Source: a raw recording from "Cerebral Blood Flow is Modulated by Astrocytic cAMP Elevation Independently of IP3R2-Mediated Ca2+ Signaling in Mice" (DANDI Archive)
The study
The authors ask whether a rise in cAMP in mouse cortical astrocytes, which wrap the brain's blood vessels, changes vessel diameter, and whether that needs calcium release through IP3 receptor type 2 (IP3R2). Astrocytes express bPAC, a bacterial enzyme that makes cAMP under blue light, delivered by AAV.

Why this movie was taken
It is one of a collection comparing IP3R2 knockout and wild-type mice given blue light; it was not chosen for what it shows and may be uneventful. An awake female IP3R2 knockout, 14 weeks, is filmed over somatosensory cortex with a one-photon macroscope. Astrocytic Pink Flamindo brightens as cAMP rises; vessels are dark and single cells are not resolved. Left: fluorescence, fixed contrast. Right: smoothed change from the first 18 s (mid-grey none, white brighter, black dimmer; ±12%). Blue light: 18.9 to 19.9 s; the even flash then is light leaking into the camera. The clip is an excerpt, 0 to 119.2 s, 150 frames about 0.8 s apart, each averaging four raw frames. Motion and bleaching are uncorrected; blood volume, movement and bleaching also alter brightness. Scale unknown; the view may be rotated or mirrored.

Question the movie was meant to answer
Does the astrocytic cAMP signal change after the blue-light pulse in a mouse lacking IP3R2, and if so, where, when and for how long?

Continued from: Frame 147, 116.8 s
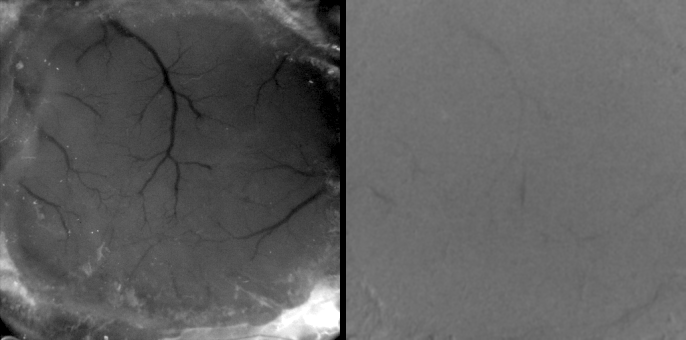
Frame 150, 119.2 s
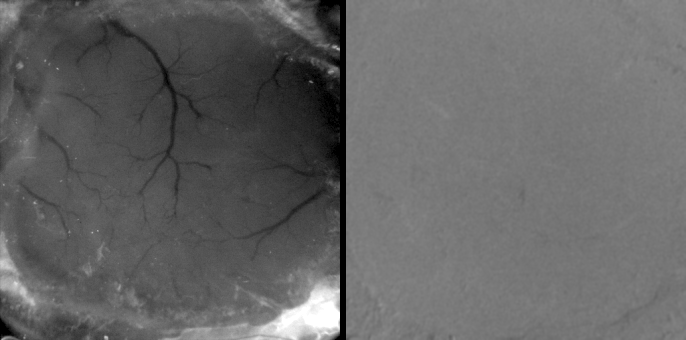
The vessels probably lose a little of the extra blood they held at 116.8 s, uncovering Pink Flamindo signal, while the astrocytes make no new cAMP that can be seen. The central trunk and the lower-cortex vessel fade in the change map, mostly by 118.4 s. The parenchyma brightens by about 1%, to just under 1% below baseline, so part of the last deficit was again reversible. Only a segment of the trunk's daughter branch stays dark, probably because it holds more blood than before the pulse.

The centre no longer outshines its surroundings. Bleaching that spared the centre should have left it brighter, so the trace at 77.6 s was more likely lingering cAMP.

Overall, this single IP3R2 knockout shows a broad, centre-weighted signal that is nearly full within about 1 to 2 s of the pulse, holds for some 20 to 25 s, halves about 36 to 45 s after it and fades by roughly 50 to 63 s. That fits bPAC synthesis and phosphodiesterase clearance without IP3R2, although blood and movement blur its size and timing. The trunk's width stays within about 3% of its resting value outside brief movements; smaller changes would be missed.

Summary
Astrocytes contact cortical vessels through their endfeet. Here bPAC makes cAMP in them under blue light, phosphodiesterases remove it, and Pink Flamindo reports the balance. Before the pulse the signal swings by about 2% as vessels fill and empty or the brain shifts slightly. The flash at 19.2 s is light leak, and its tail still adds 3 to 4% everywhere at 20.0 s. By 20.8 s a centre-weighted signal remains, 6 to 7% above baseline in the centre and lower cortex. Brightness then reaches 9 to 10% near 27 s, but the margins rise almost as much, so most of that growth is probably blood. The centre's excess over the margins, about 3.5 to 4%, is there from 20.8 s and holds until roughly 40 to 45 s, as expected if bPAC synthesis outlasts the light. It is halved by about 56 to 65 s and gone by about 70 to 83 s, probably as bPAC relaxes and phosphodiesterases clear cAMP. No second rise follows up to 119.2 s, and the central trunk shows no lasting change in width.

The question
Yes for this recording, with limits. The astrocytic signal rises after blue light in this IP3R2 knockout, most in the central and lower cortex. It is nearly full within 1 to 2 s of the pulse, holds for about 20 to 25 s, and enters background about 50 to 63 s after it; 20.8, 35.2 and 50.4 s show this. The best evidence for cAMP is that the centred pattern persists for tens of seconds and then fades: light leak ends with the pulse, and blue-light brightening of another mApple-based sensor lasts under a second or so (PMC11095934). The highest brightness, near 27 s, is not a reliable peak. Blood, movement and bleaching blur size and duration, and no bPAC-free control is shown. A second recording of this mouse and two wild-type recordings also rise within a few seconds and fade over about a minute, but too few animals are compared here to say whether loss of IP3R2 alters the response. Diameter changes below about 3% of the trunk would be missed.

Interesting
1. The signal holds for over 20 s in the dark. Relaxing bPAC balanced against phosphodiesterases could cause this; in neurons the bPAC-driven current halves in about 10 s (PMC8522238). Sensor saturation could also flatten it. I am moderately confident it is cAMP. Inactive bPAC, a cAMP-insensitive sensor and phosphodiesterase inhibition would test it; inhibition should prolong the decay.

2. The response fades earlier in the upper cortex, later in the lower cortex, and last beside the central trunk toward the dark corner, where an excess of about 0.7% remains at 77.6 s. The same order appears in a second recording of this mouse, so it is probably real, but light delivery or expression could set it as well as clearance. My confidence is moderate in the pattern and low in the cause. Maps of bPAC, sensor and light delivery would test it.

3. Vessel contrast keeps waxing and waning before and long after the pulse, often opposite to tissue brightness, so spontaneous changes in vascular tone may persist without IP3R2. One segment of a daughter branch also stays darker from the pulse to the end, centred on the vessel; it may hold more blood, but this single segment does not show a bPAC effect. Simultaneous haemoglobin reflectance, pupil, breathing and movement recordings, compared with wild type, would separate arousal from displacement.

